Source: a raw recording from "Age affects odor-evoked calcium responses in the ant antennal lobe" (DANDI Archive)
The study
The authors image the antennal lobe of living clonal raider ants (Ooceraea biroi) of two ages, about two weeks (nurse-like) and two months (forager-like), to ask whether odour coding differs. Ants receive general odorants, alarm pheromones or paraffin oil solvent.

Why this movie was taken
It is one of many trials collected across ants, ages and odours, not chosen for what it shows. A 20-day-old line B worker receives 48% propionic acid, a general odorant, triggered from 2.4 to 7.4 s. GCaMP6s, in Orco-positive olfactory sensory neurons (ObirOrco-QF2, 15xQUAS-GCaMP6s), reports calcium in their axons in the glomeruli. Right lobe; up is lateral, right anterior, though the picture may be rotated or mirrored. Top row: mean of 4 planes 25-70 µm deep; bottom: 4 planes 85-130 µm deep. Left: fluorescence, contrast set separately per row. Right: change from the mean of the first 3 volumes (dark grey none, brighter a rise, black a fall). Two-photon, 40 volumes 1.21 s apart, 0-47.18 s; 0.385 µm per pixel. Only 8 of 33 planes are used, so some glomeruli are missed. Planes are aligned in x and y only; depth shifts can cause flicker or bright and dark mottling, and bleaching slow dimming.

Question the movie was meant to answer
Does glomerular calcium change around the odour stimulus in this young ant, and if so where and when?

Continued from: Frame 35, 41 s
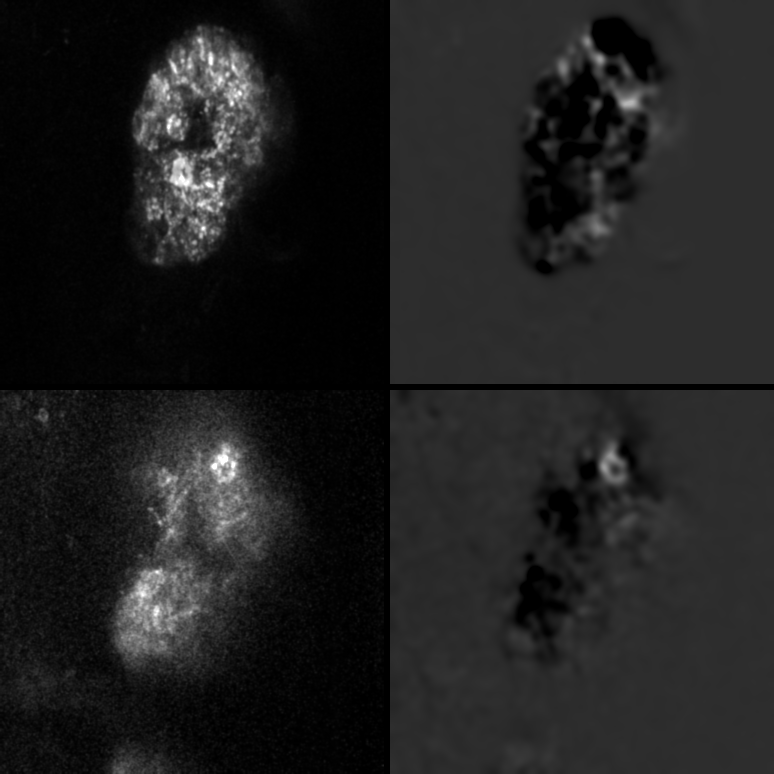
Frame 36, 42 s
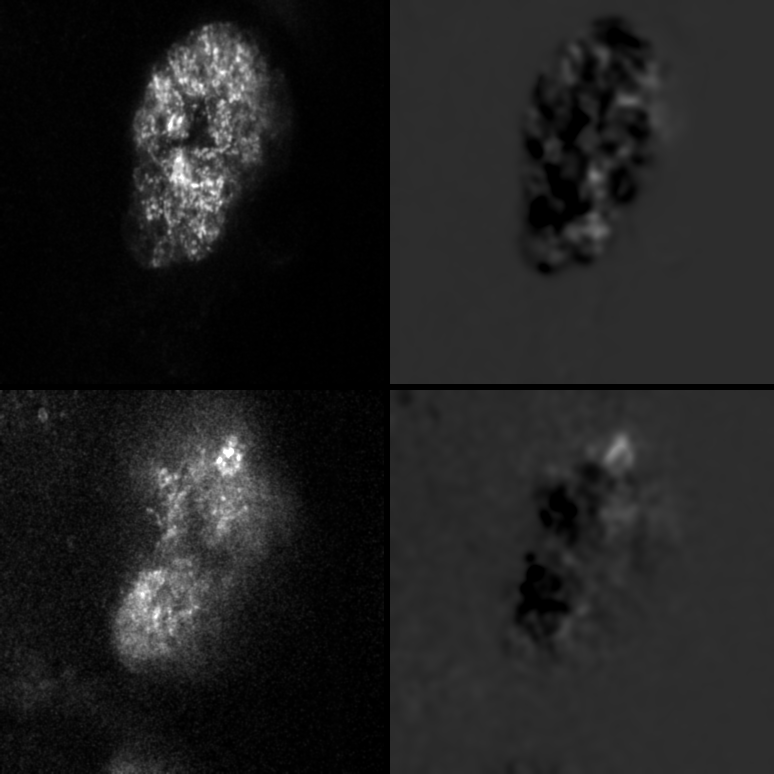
The antennal lobe completes more of its recoil, about 35 s after propionic acid ended, with the superficial end following one volume behind the region around the core. Axon terminals refill the end that was still withdrawn at 41 s, so its broad fall shrinks and breaks up, while the unlabelled core narrows. This delay supports tilt or deformation, with parts of the lobe relaxing at different rates, as might happen after a muscle contraction.

In the deeper second mass, the terminal cluster loses its clear ring, becomes an irregular clump and shifts slightly outward. Its rise changes from a ring to a weaker wedge and moves with it, and the falls that flanked it largely disappear. Calcium decay could dim a glomerulus but would not move it, so the spontaneous activity I considered at 41 s now looks less likely.

Falls beside the core and in the deeper first mass persist, consistent with lasting displacement, perhaps with bleaching. No late odour response emerges.

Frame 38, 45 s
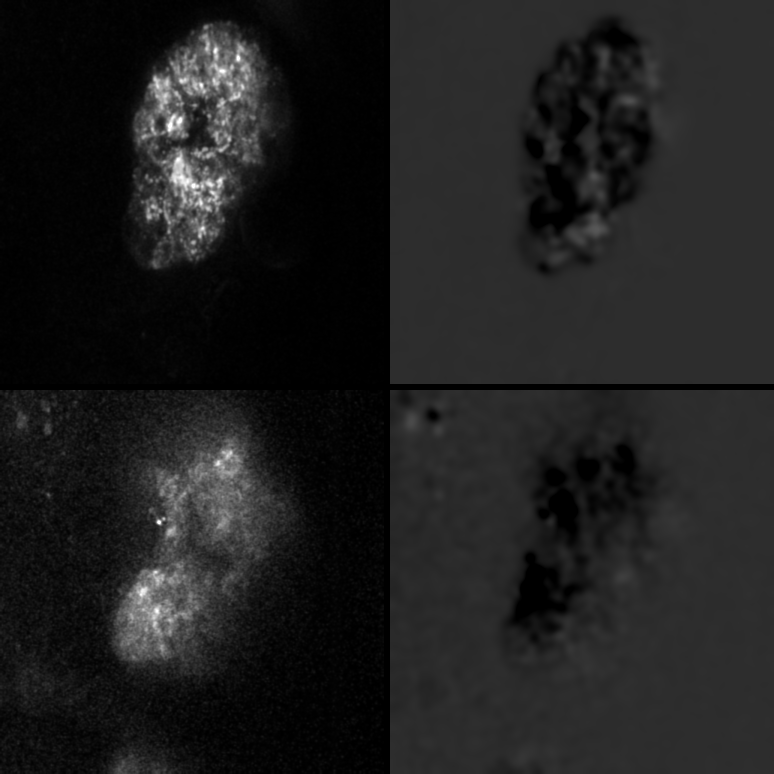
The deeper part of the antennal lobe moves again nearly 38 s after propionic acid ended, while the superficial part stays almost still. At 44 s the axon terminals at the end of the deeper second mass keep their clumped outline as their rise weakens. That step alone could be calcium decay. By 45 s, however, the clump has become a few faint spots, and falls replace the rise and spread across that mass. Tiny bright points also reappear along the inner edge of the cleft side.

Small round structures well outside the lobe, probably cells or autofluorescent bodies, change position in the same volume, leaving a fall beside a rise. Such pairing supports displacement rather than suppression of the terminals.

The superficial terminals keep their outlines. The same deep-only shift came at 39 s, one volume before the superficial neuropil moved. Because the planes of a volume are scanned in turn, this may be the start of a movement of the whole lobe caught only by the deeper planes; a deformation confined to the depth is the alternative. No new odour response emerges.

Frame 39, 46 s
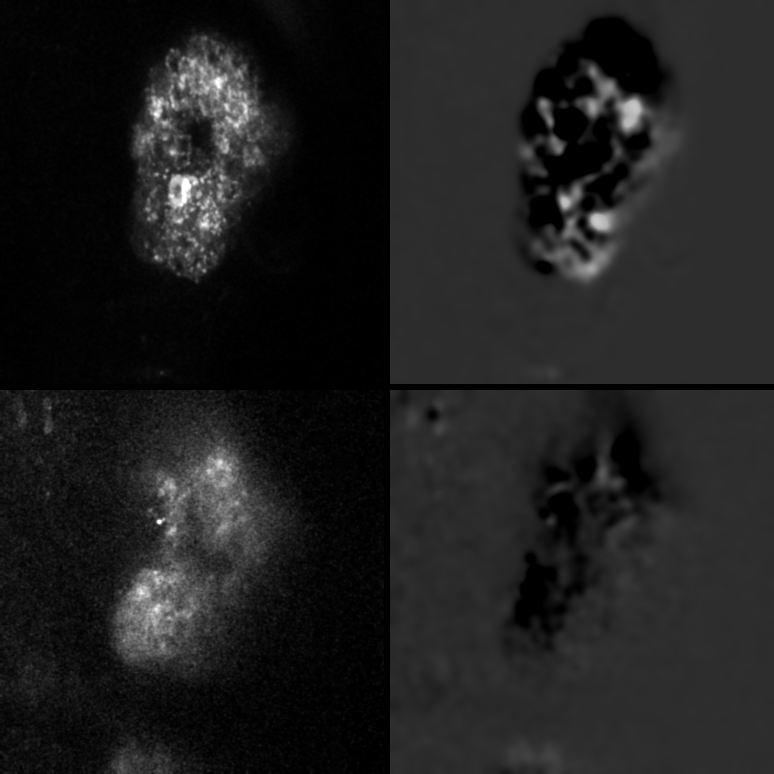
The antennal lobe makes a third abrupt jump, nearly 39 s after propionic acid ended, and the superficial part now follows the deeper shift seen at 45 s. This displacement resembles the one at 31 s more than the smaller one at 40 s. The superficial axon terminals withdraw about 5 µm from the same end, leaving a broad fall, and extend at the opposite end, while the unlabelled core widens.

The crisp ring reappears below the core, but about 6.5 µm farther from it than at 33 and 40 s. The glomerulus has therefore been carried sideways with the tissue as well as cut again through its middle. A small rise overlaps part of it, but it arrives with the new position and is not good evidence of activation. The brightest rises, on one flank and toward the extended end, likewise accompany rearranged terminals.

In the deeper second mass, the fall deepens along the outer margin beside a narrow rise, as expected if the terminal cluster shifted inward, while the labelled structure beyond the lobe brightens. Repeated jumps suggest muscle contractions or struggling, although three cannot establish a rhythm. There is no new odour response.

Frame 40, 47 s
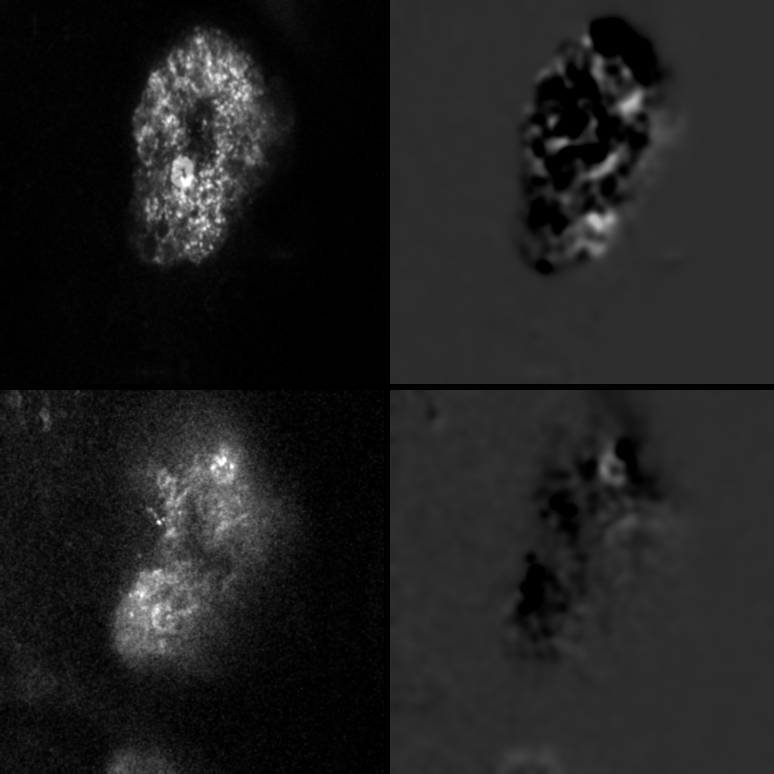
The antennal lobe begins to recoil from its third jump as the recording ends, about 40 s after propionic acid stopped. Superficial axon terminals refill part of the end they had left, narrowing its fall to the outer margin, and draw back from the opposite end. The ringed glomerulus moves about 6.5 µm back toward the unlabelled core, to the place it held at 33 and 40 s, and its dark centre shrinks. It therefore travels with the tissue as well as being cut at another level, without a matching rise. The superficial pattern as a whole now resembles those two volumes closely, so the lobe passes through the same intermediate position each time.

In the deeper second mass, the ring-like terminal cluster returns with a ring-shaped rise, as at 41 s. Spontaneous calcium entry cannot be excluded, but the rise again tracks the outline.

Overall, this young ant shows one probable Orco-positive response to propionic acid: a faint, transient calcium rise in a dim flank glomerulus from about 7 to 15 s. Repeated brain movement dominates the other changes, so further weak input, or input in the omitted planes, could have been missed.

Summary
Orco-positive olfactory sensory neurons carry odour signals from the ant's antenna to glomeruli in the antennal lobe. When these neurons fire, calcium enters their terminals and GCaMP6s brightens, but the signal also depends on which terminals lie in the imaged planes. At 0 s the lobe is at rest. After propionic acid begins (2.4-7.4 s), small rises and falls appear side by side. From 7 s one dim glomerulus on the flank of the superficial lobe brightens, peaking about 30% above rest near 11 s and returning to rest by 16 s. From 10 s, falls deepen across the lobe. A rise at one end lasts from about 11 s, plateaus to 22 s and fades slowly; it accompanies altered axon outlines and is probably drift. The lobe then moves abruptly, strongly at 31 s, weakly at 40 s and strongly again at 46 s, recoiling after each. In the second and third jumps the deeper planes change one volume before the superficial ones, perhaps because planes are scanned in turn. The cause of the movements is not visible; muscle contraction or struggling is likely.

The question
Yes, but weakly. The flank glomerulus is the one probable odour response, beginning about 5 s after the trigger. Its neighbours darken while it brightens, and it recovers while they do not. In a second propionic acid trial from this ant, the matching spot rises by about 90% and falls on a similar schedule. A solvent trial from the same ant shows no comparable rise and fall there, but a jump in its first volumes disturbed the baseline, so this is a weak control. The small cluster below the unlabelled core at 5, 7 and 8 s tends to follow a faint arc outside the lobe and is better explained by movement. The later end and mid-lobe rises also recur in the second trial, but as slow plateaus with changed outlines, so repetition alone does not make them responses. Further weak input, suppression, or responses in omitted planes cannot be excluded. One young ant cannot address age.

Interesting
1. The flank glomerulus responds late and outlasts the pulse, and the response differs about threefold between two trials of the same odour. Slow odour delivery, adaptation or a different depth of cut could explain this. I am fairly confident of the response and unsure of the reason for the difference. Measuring odour arrival at the antenna and repeating trials with solvent interleaved would help.

2. One superficial glomerulus appears as a crisp ring at 33, 40, 46 and 47 s and fills in at 34 and 41 s. Its Orco axons may occupy mainly the rim, leaving the centre to other neurites. I am moderately confident; high-resolution stacks with projection-neuron and synaptic labels would test this.

3. The large jumps are not locked to the odour: they come at 31, 40 and 46 s here, near 34 s in the second odour trial and within the first 4 s of the solvent trial. They probably reflect spontaneous muscle activity or struggling. Filming the body during imaging would test this. A terminal cluster at the end of the deeper second mass also brightens repeatedly, but its outline changes too; a calcium-insensitive red reporter in the same axons could separate activity from movement.

